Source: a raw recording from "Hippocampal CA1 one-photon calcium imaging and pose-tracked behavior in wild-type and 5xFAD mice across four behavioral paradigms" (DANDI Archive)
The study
The collection was made for asking how CA1 cells represent place, movement, objects and context across days, genotypes and treatments (saline or the NMDA-receptor blocker MK-801), in open fields and a contextual fear task. This is one of 201 sessions from 47 mice, not chosen for what it shows.

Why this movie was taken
It is the memory test (S3) of mouse F14, a 12-month-old 5xFAD male, freely moving. It explored the chamber 14 days earlier and got a footshock then saline 7 days earlier; no shock or injection today. Dorsal CA1 is seen through a GRIN lens; GCaMP6s brightens as calcium rises in active neurons. Left: fluorescence, fixed contrast. Right: local dF/F above each pixel's 30th percentile, diffuse background removed, black 0 to white +42.7%; field-wide changes show only on the left. Pixels 2.5 µm, each panel about 960 µm wide. 178 frames, about 0.34 s apart, each averaging 10 raw frames, so faster changes are blurred; rigid motion correction, no bleaching correction. The clip starts 8 s into the session. Scored freezing: 6.7-7.9, 19.9-20.9, 23.8-26.1, 33.5-35.8, 48.0-49.1, 58.3-59.4 s.

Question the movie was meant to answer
Which CA1 cells are active, when and where, and does activity differ between freezing and moving?

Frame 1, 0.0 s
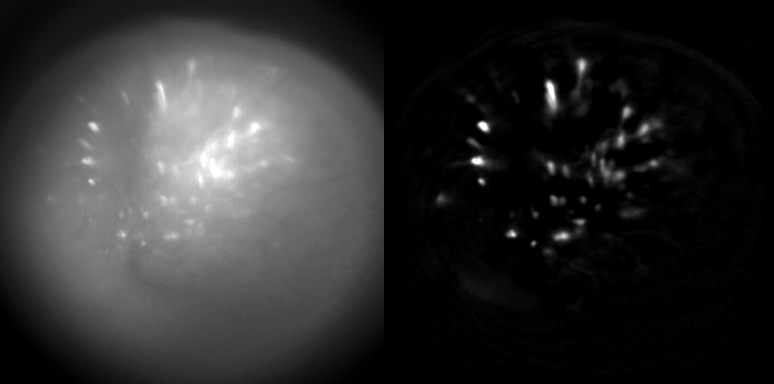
Dozens of CA1 neurons hold raised calcium at once as the mouse, not freezing and with strong body motion over the first two seconds, moves about the chamber where it was shocked a week ago. Pyramidal cells dominate this layer, though the label alone does not identify each cell. They combine CA3 and entorhinal inputs, and their spike bursts open voltage-gated calcium channels. GCaMP6s reports that calcium within a few hundred milliseconds but fades over a second or more, so this frame sums recent firing. In other work, sparse, changing groups of these cells encode place and context, and reactivation of some supports fear recall. In 5xFAD mice of this age, heavy amyloid typically accompanies synapse loss and abnormal excitability; plaques are not visible here. The test is whether the active group changes between movement and freezing.

Compact somata fire near the field's centre and lower half, while the strongest signals come from a few cells toward its left and upper edges. Some stretch into radial streaks, perhaps proximal dendrites, but off-axis lens blur could do the same. A diffuse glow around the central cluster probably mixes neuropil and out-of-focus cells. So many cells lit together suggests a shared burst of activity, though bleaching from a brighter start could contribute; later frames should separate these.

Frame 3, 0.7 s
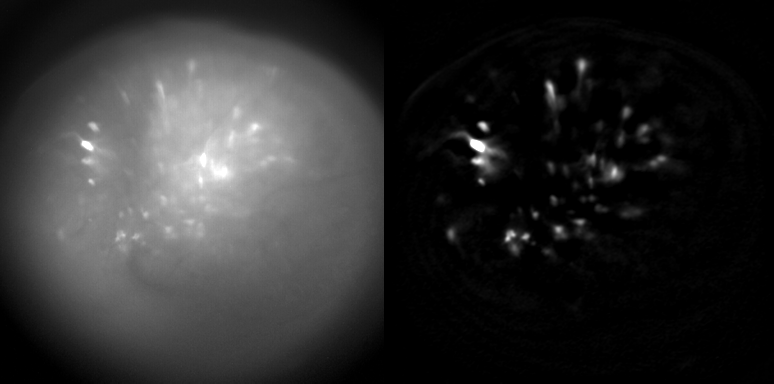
One neuron near the left edge fires a strong burst, most of its rise fitting within about a third of a second. It was only faint before, between two cells already active, and it stays very bright at 0.7 s. Its calcium signal also fills a curved process running outward. Such a bend is hard to explain by radial lens blur, so here at least a neurite is likely, probably a dendrite loaded with calcium by back-propagating spikes. The fan on its inner side could be more dendrites or scattered light.

A tight group of small somata at the lower left brightens next, by 0.7 s, while the elongated cell at the top and many cells near the centre and right dim. This unequal fading, with new cells joining, argues for turnover of the active group rather than bleaching, as GCaMP6s signals decay after earlier firing. No freezing is scored here, so turnover occurs without a switch into freezing.

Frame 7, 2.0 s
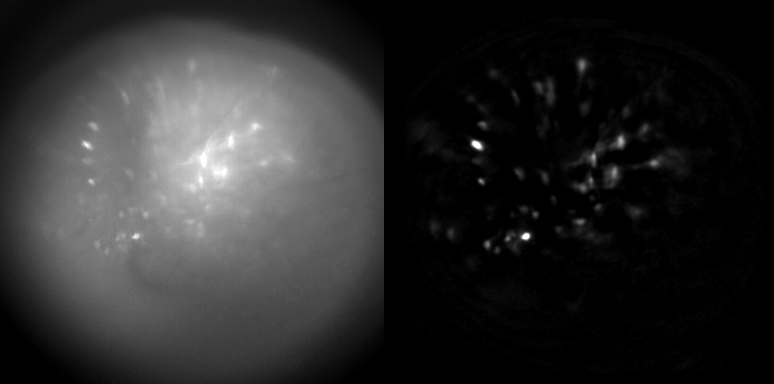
A second neuron, in the lower-left cluster, now fires a strong burst: between 0.7 and 1.0 s its soma jumps from dim to very bright, and calcium fills a thin process running away from it. A neighbour further left peaks about a third of a second later. The close timing could reflect shared input, but two cells are too few to show it.

In both this cell and the earlier left-edge burster, the neurite signal fades within about a second while the soma stays bright. Thin dendrites generally clear calcium faster because of their high surface-to-volume ratio, though here the weaker signal may simply drop out first, since the somata saturate the display. The left-edge fan fades along with its process, so it probably came from the same burst.

Other cells toward the centre take turns, and a right-of-centre cell strengthens by 2.0 s as the elongated upper cell fades. Turnover continues with no freezing scored.

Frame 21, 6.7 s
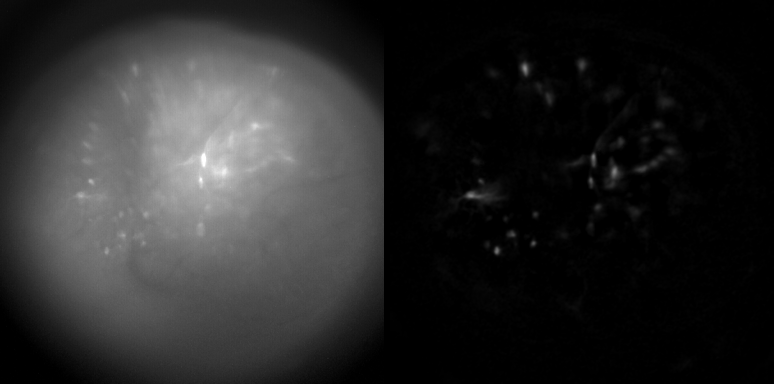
CA1 activity thins out just before the first scored freezing bout, which begins at 6.7 s. The two strong bursters fade first: the left-edge cell is dim by 3.7 s and the lower-left one declines more gradually, as expected when spiking stops and calcium is cleared. Other cells take over from 3.7 to 5.0 s, including an elongated upper cell and a pair left of centre, but most weaken together by 6.0 s. Because GCaMP6s lags firing, their spiking probably dropped earlier still. Slowing before immobility could withdraw movement-related drive, but one bout cannot show it.

The network is not silent: an upper-left cell brightens by 6.7 s, and a different left-edge cell, about 120 µm below the earlier burster, lights up with thin branches, probably calcium-filled dendrites. Its broader inner fan could be dendrites or scatter. A slight focus shift, hinted at by crisper vessels, could contribute to both the dimming and these branches.

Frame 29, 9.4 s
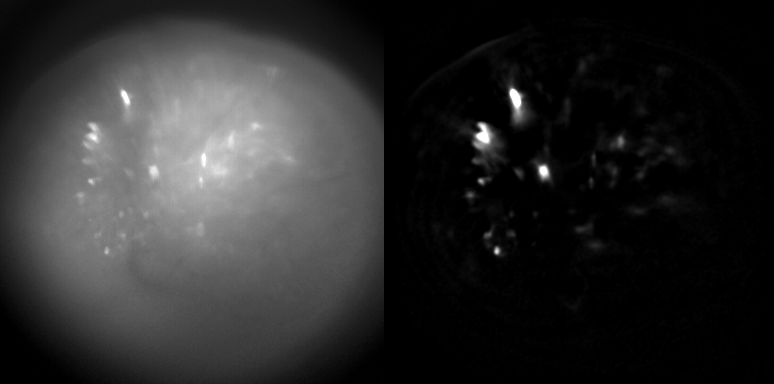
CA1 stays sparse through the freezing bout, then a group of cells fires together about a second after it ends at 7.9 s. Within the bout, the left-edge cell bursts to a peak at 7.1 s, so freezing does not silence every cell. Its soma and inner fan rise together at 6.7 s and peak together, but the fan then falls faster: relative to the soma it drops about fourfold between 6.7 and 7.7 s. Scattered light from the soma should keep a steady ratio, so dendrites that clear calcium faster look more likely than scatter alone.

In a single step between 8.7 and 9.1 s, an elongated cell at the upper left, about 90 µm from the elongated cell active at the start, brightens strongly with several neighbours along the left flank. A cell left of centre rises in the same step and peaks at 9.4 s. They probably share an excitatory drive, perhaps linked to renewed movement or a place-related input, though a population burst during stillness would look similar. The rim and central glow also shift, so tissue motion or refocusing may contribute, but these large, cell-specific rises are hard to explain that way alone.

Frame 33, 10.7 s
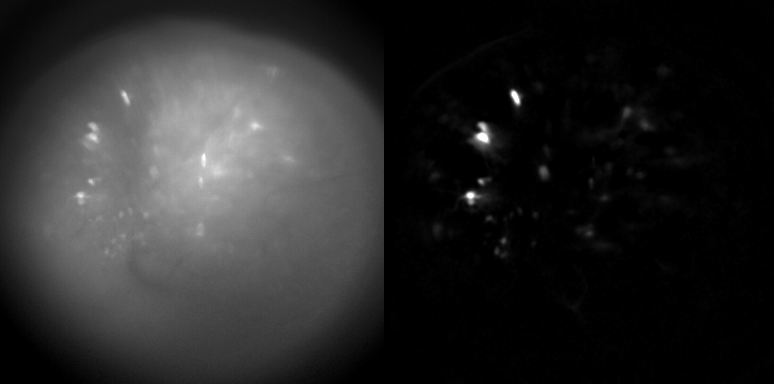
The grouped burst decays, and then part of the left flank fires again while no freezing is scored. The cell left of centre fades steadily from its 9.4 s peak to a weak signal by 10.7 s, as expected when spiking stops and GCaMP6s slowly releases calcium. The elongated upper cell keeps a bright soma while the haze below it shrinks.

Between 10.1 and 10.4 s, a left-edge neuron jumps from faint to very bright, with thin processes running outward and a fan inward. By position and shape it is probably the cell that burst during freezing; if so, its firing is not exclusive to immobility. The upper-left pair, already fading, brightens again in the same step, and its fine-stranded inner fan returns. This near-coincidence hints at shared input, but 0.34 s sampling cannot show synchrony. Because neighbours keep fading meanwhile, a focus shift alone is an unlikely cause.

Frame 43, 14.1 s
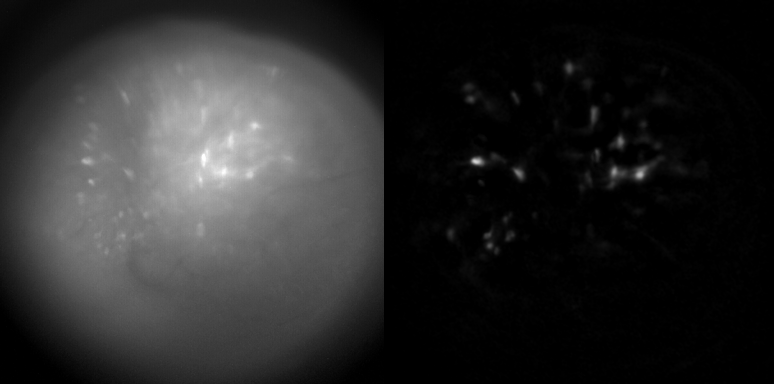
CA1 activity moves away from the upper-left cells toward neurons right of centre, with no freezing scored. The upper-left pair and the elongated upper cell fade over about 2.5 s, as expected when firing stops and calcium is cleared. A lower-left cell peaks briefly near 11.4-11.8 s. At 12.4 s the left-edge signal is two touching somata of similar brightness, so bursts I assigned to one cell there may include its neighbour.

The somatic signal is weakest around 12.8-13.4 s. This lull during non-freezing weakens the idea that thinning marks approaching immobility. The diffuse central glow dips by about 5% at the same time and recovers by 14.1 s, so neuropil or deeper cells probably quieten together with the somata, although a brief focus change could lower both.

By 14.1 s two right-of-centre cells brighten together, joined by a band that also appeared at 11.4 s, perhaps a calcium-filled neurite or blurred cells between them. A left-flank cell that had faded after 12.4 s fires again, so some cells return in repeated bouts.

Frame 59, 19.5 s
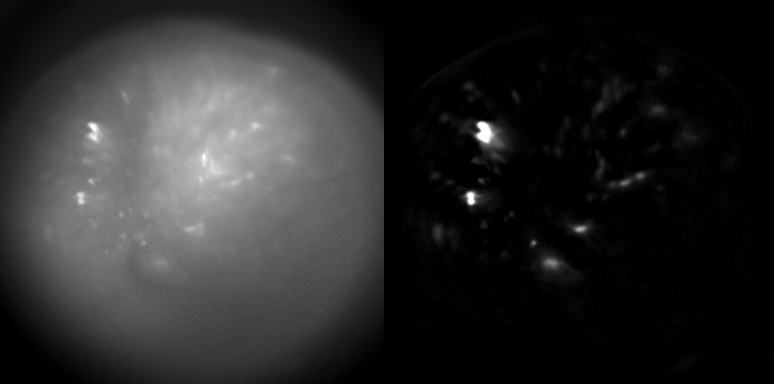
CA1 goes quiet, then a few cells fire strongly before the second freezing bout at 19.9 s. The right-of-centre cells and the lower-left group weaken to a low point near 16.8 s. In the next third of a second, by 17.1 s, a left-flank soma and the upper cell of the left-edge pair, about 150 µm apart, both burst almost from baseline, which suggests shared input. The flank cell dims, then by 19.5 s saturates along with a touching neighbour, while the lower left-edge cell, much weaker at 17.8 s, now matches its partner. These later, separate rises show distinct neurons.

From 18.1 s a branched structure about 200 µm long lights up right of centre, and it largely fades by 19.5 s. It runs across the radial streaks, so a soma with calcium-filled dendrites is likelier than lens blur, though its cell type is unknown. Two hazy sources below the centre join by 19.5 s, perhaps deeper cells. The rim shifts too, so refocusing may contribute.

Unlike the first bout, this approach to freezing brings more activity, weakening thinning as a precursor.

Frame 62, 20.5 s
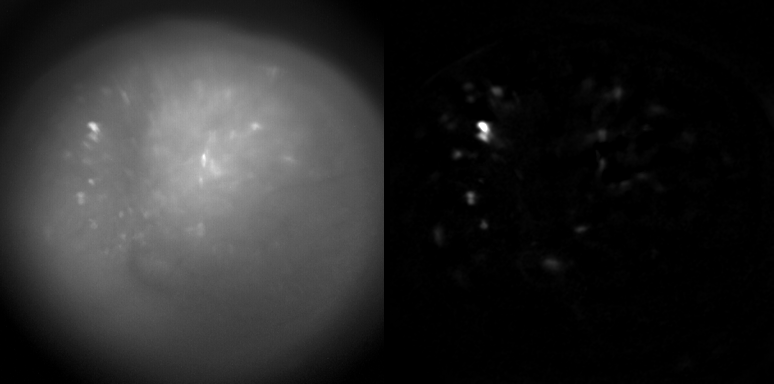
CA1 activity winds down as the second freezing bout begins at 19.9 s, but the decline starts slightly earlier. The left-edge pair is already dimmer at 19.8 s and keeps fading in both somata, as do the two hazy sources below the centre. With GCaMP6s's slow decay, their spiking probably fell before the mouse was scored as immobile, so much of the signal during early freezing is left over from earlier firing.

The left-flank neighbours now separate: the upper soma still saturates the display at 20.5 s, while the lower one dims, so the upper cell probably fired more or longer. The haze beside them shrinks first, which fits either dendrites or weaker scattered light.

Freezing again does not silence every cell. A small soma above the flank pair and another below the left-edge pair brighten modestly by 20.5 s. The rim signal also fades, so settling tissue may add to the general dimming, and earlier lulls without freezing argue against a freezing-specific drop.

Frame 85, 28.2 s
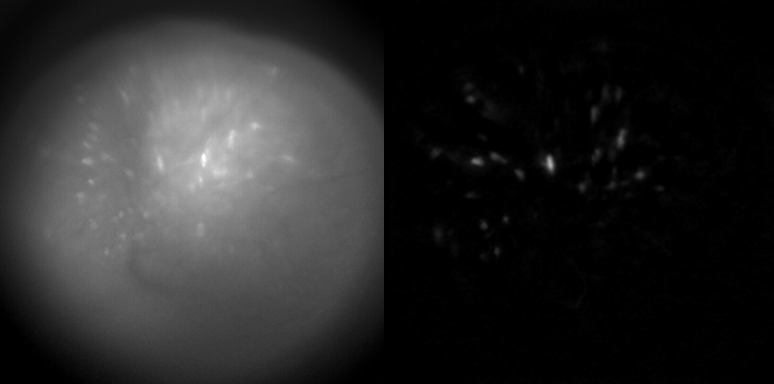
CA1 becomes active again after the second freezing bout, thins into the third (23.8-26.1 s), then recovers. By 23.2 s many cells right of centre and in a chain toward the left flank are active; by 24.2 s most have dimmed. That is fast for GCaMP6s, and the central glow weakens too, so a focus shift may add to reduced firing.

Freezing again leaves some cells active. A cell left of centre more than doubles in the step to 23.8 s, so its spiking probably began at or just before the bout. The upper flank soma, which had been fading, fires again to a peak at 24.5 s, and a right-of-centre cell with a hazy band goes from nearly silent at 24.5 s to bright at 24.8 s; both rises fall well inside the bout. All three then decay. The left-of-centre cell nearly disappears by 27.2 s and peaks again at 28.2 s without freezing, so it is not freezing-specific.

At 26.9 s the lower flank neighbour carries the signal, confirming two separately firing cells. Small lower-left cells return as well. Recovery has now followed all three bouts, which fits renewed movement drive, but lulls elsewhere make that tentative.

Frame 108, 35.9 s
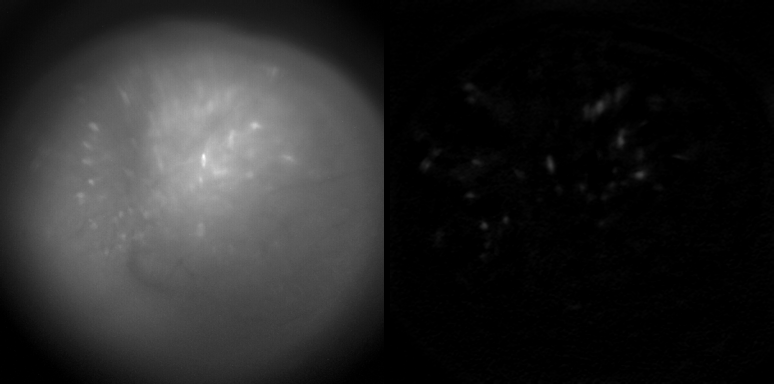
Before the fourth freezing bout (33.5-35.8 s), CA1 activity passes from two touching pairs on the left flank to a broad burst, then collapses. The lower flank soma and the upper left-edge cell again rise in the same step, by 28.5 s, as they did at 17.1 s, and the left-edge pair saturates by 28.9 s with a wide inner fan and fine outer branches. The upper flank soma follows at 29.5 s. The left-edge pair then switches partners: its lower soma leads at 29.5 s, its upper soma at 31.9-32.2 s, so the two fire independently.

At 32.2 s, neurons right of centre brighten along two bands, each over 200 µm long, and the central glow rises. Both bands closely match the pattern at 18.5 s, so the same neurons or processes are probably reactivated, perhaps by a returning place-related input, though a focus shift could add to it. The bands fade by 33.2 s, before freezing is scored, while a column of left-flank somata stays active, including lower cells that have just brightened.

Most cells are dim by 34.6 s. The left-of-centre cell, faint at 33.2 s, is instead modestly brighter, as in the third bout, but its 28.2 s peak shows it is not freezing-specific. No rebound has appeared by 35.9 s, just after the bout.

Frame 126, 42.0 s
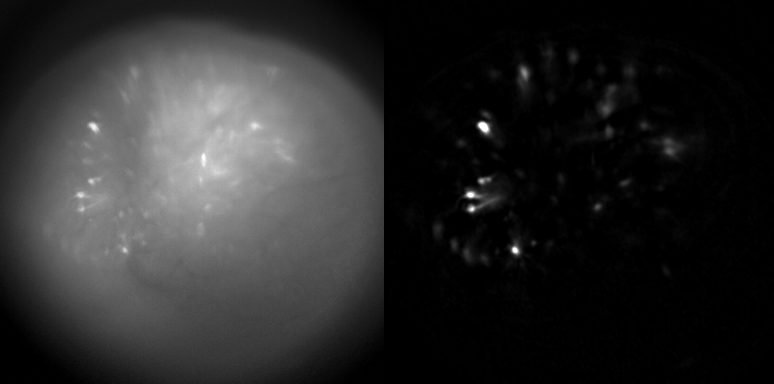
CA1 stays weakly active for about five seconds after the fourth freezing bout, then a few left-flank neurons fire strongly in turn, with no freezing scored. The delay weakens the rebound suggested after the first three bouts. The lull is not silence: two cells left of centre brighten at 37.9 s, dim at 38.9 s and return at 40.0 s. This could be repeated firing, but a brief focus shift could contribute, since many other cells dim and recover with them.

By 41.0 s an upper left-flank neuron bursts from faint to saturated, with a broad inner fan. By 42.0 s the soma has shrunk somewhat and the fan is nearly gone; dendrites clearing calcium or weaker scatter fit equally well. Two lower flank somata, a smaller neighbouring pair and a compact lower-left cell have now joined. A thin, curved process outside the two somata is probably a neurite, whereas their straight inward streaks could be lens blur. Their near-coincident rises hint at shared input, perhaps place-related.

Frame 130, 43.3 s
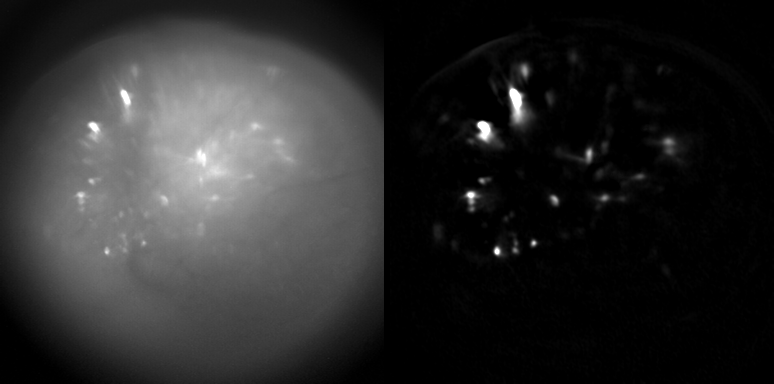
CA1 activity keeps moving between neighbouring neurons, still with no freezing scored. An upper cell, the one that lit briefly near 6.4 s, peaks at 42.3 s and fades, then the elongated neuron just below it, last strongly active at 9-12 s, goes from undetectable at 42.6 s to saturated at 43.3 s, probably through a spike burst. The still-saturated upper left-flank neuron gains an active touching partner by 43.0 s. In the lower-left cluster, the compact cell dims as one neighbour on each side brightens. A neuron far to the right peaks at 42.3-42.6 s with hazy extensions.

Near the centre, one soma peaks around 42.3-42.6 s, and as it dims another about 50 µm away lights up with a thin process roughly 80 µm long. The process runs obliquely, so it is probably a dendrite. These handoffs could reflect changing place-related input, though position is not shown here.

Between the two lower flank somata a third source appears as the lower soma and its streak fade; by position it is the lower cell of the left-edge pair. The rim brightens too, so a focus shift may contribute, but simultaneous opposite changes between close neighbours favour separate firing.

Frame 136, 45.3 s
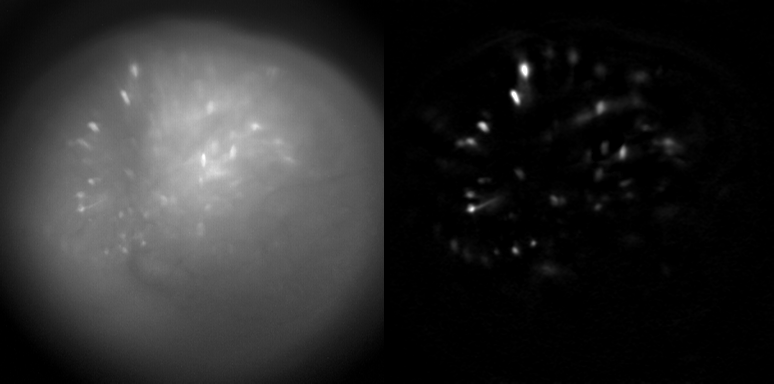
CA1 keeps rotating its active neurons, now with fresh bursts near the centre and still no freezing scored. The two saturated upper-flank signals decay slowly, and the haze below each goes first, fitting either dendritic clearance or weaker scatter. The upper cell that had handed over to the elongated neuron just below it rises again by 45.3 s while that neuron fades, so the exchange reverses and the first cell fires repeatedly. The lower flank soma also returns with its inward streak as its upper neighbour weakens; the streak is close to radial, so lens blur remains possible.

Right of centre, one neuron jumps from little signal at 44.7 s to bright at 45.0 s, with fine branches that mostly fade by 45.3 s while its soma persists. As they fade, another soma above the centre lights up within a band about 200 µm long. The same soma and band appeared at 18.5 and 32.2 s, so this is probably one neuron firing repeatedly. The band crosses the radial direction, so calcium-filled dendrites from a strong burst are likely, though neighbouring neuropil could contribute.

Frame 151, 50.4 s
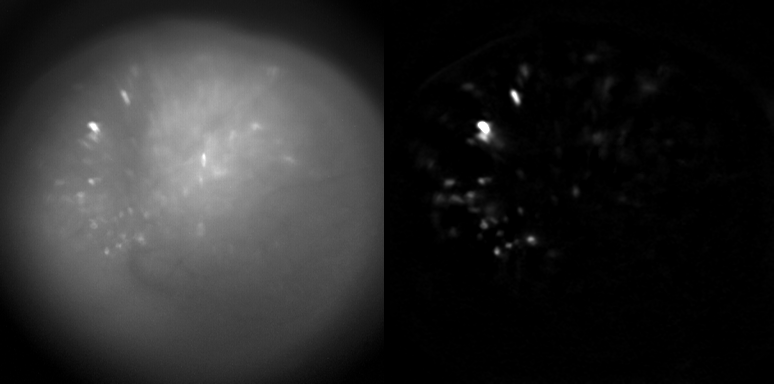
CA1 carries a relay of local bursts into and through the fifth freezing bout (48.0-49.1 s). At 46.3 s a chain of small lower-left somata fires, its top cell saturating, and three lower flank cells dominate by 47.0-47.7 s. Above the centre, a soma about 30 µm from the earlier band's cell lights up at 47.3-47.7 s with its own steeper, shorter band, which favours individual dendrites over one shared neuropil band.

As freezing starts, the three flank cells dim, but other cells begin. The elongated upper-left neuron jumps to very bright in the step to 48.0 s, so it probably fired at or just before the onset, and the upper left-flank neuron goes from silent to bright by 48.3 s, probably within immobility. Both sag by 49.0 s and saturate by 49.4 s, just after the bout, so each fires at least twice. The flank neuron's inner fan then shrinks, leaving its touching partner visible.

By 50.4 s several lower-left cells return while those right of centre nearly vanish. This is redistribution rather than a general rebound, though the rim shift and weaker central glow suggest that refocusing contributes to the right-side loss.

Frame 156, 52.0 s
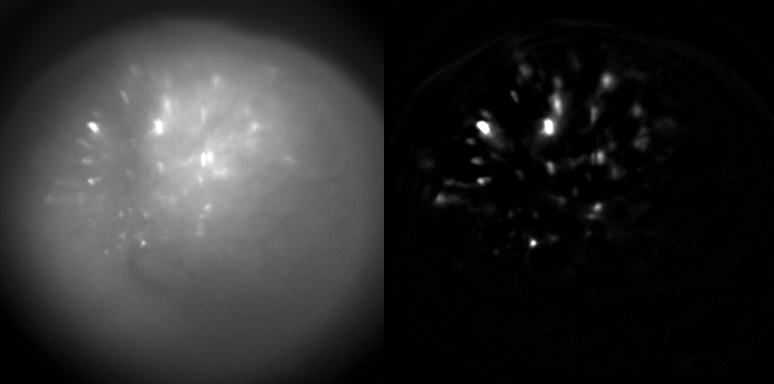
CA1 regains broad activity about two to three seconds after the fifth freezing bout, as firing spreads from the left flank to cells above and right of centre. An upper-central neuron brightens with a curved haze by 51.0 s, dims, then strengthens again. By 51.7 s, somata and probably neurites form a band over 200 µm long right of centre. The following step brings the sharpest burst: a neuron about 60 µm below the upper-central one saturates where there was only haze. A compact lower-left cell also turns very bright, with a thin process, probably a neurite.

This looks like shared excitation, since the central glow rises too, although the rim shift at 52.0 s suggests refocusing contributes. The elongated upper-left neuron keeps fading meanwhile, so focus alone is an unlikely cause. The upper left-flank neuron's fan shrinks and then returns, suggesting renewed firing. Recovery therefore follows this bout, but with a delay, as after the fourth, so it is not locked to the end of immobility.

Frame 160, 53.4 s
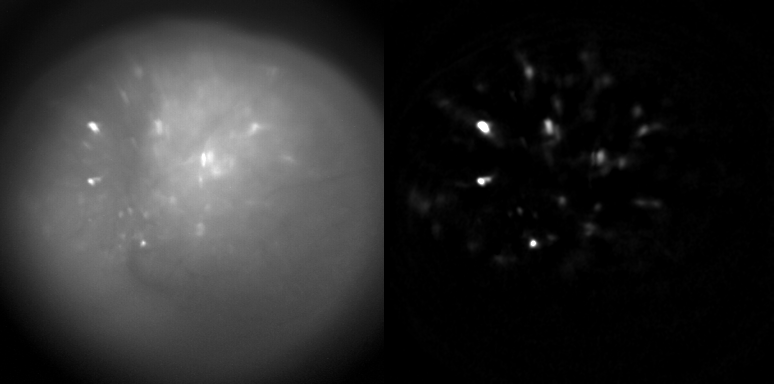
The broad CA1 burst is breaking up into a few persistent cells, still with no freezing scored. The neuron below the upper-central one stays saturated until about 53.1 s and then drops, exposing a curved, weaker source beside it that could be a neighbour or a neurite. Most right-of-centre somata fade over the same second, as expected once spiking slows and GCaMP6s releases calcium.

New firing overlaps this decay. A neuron below the centre jumps to bright at 52.4 s with a short process, then fades to weak by 53.4 s, while the lower flank soma rises to saturation and holds. The compact lower-left cell's neurite fans into fine branches by 52.7 s; these are nearly gone by 53.4 s while its soma stays bright. The branching strengthens the neurite reading, though weaker signals also drop out of view first.

An upper cell brightens at 53.4 s. The rim signal fades by then, so refocusing may add to the dimming, but the cells' opposite changes favour turnover.

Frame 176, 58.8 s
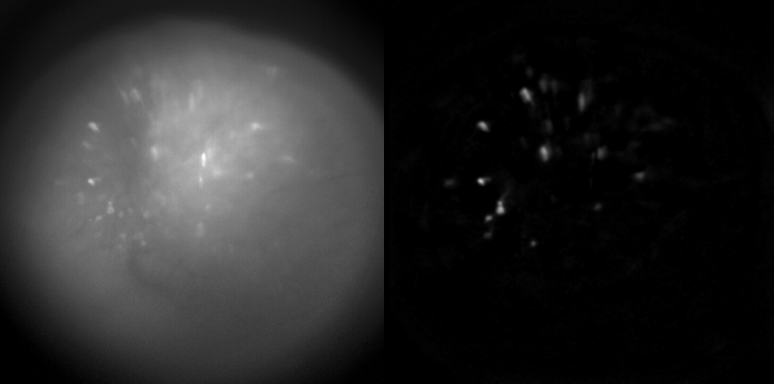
CA1 builds another broad burst, which decays before the sixth freezing bout begins at 58.3 s. A neuron just left of and below the central cluster saturates by 54.4 s and is weak again by 56.1 s. At 54.4 s two touching lobes inward of the upper left-flank neuron also light up, and they fire more strongly at 55.7-56.1 s. Meanwhile upper cells light in changing groups, and by 56.1 s a curved chain of somata above the centre fires with the central cluster. The central glow rises too, so shared excitation of somata and neuropil is likely, though refocusing may contribute.

By 57.8 s most of these cells and the compact lower-left cell have dimmed, while the upper left-flank neuron remains bright until it drops by 58.8 s. Its inner fan returns at 55.1 s, so it probably kept firing in bouts rather than decaying from a single one.

An upper cell bursts at 58.1 s, just before the bout, and is already fading by 58.8 s. The top of the lower-left chain, with a faint inward fan, lights up at 58.4 s, and a left-of-centre cell rises from then to a peak at 58.8 s. Given the sensor's lag, the chain cell may have started before freezing; again the active group changes without falling silent.

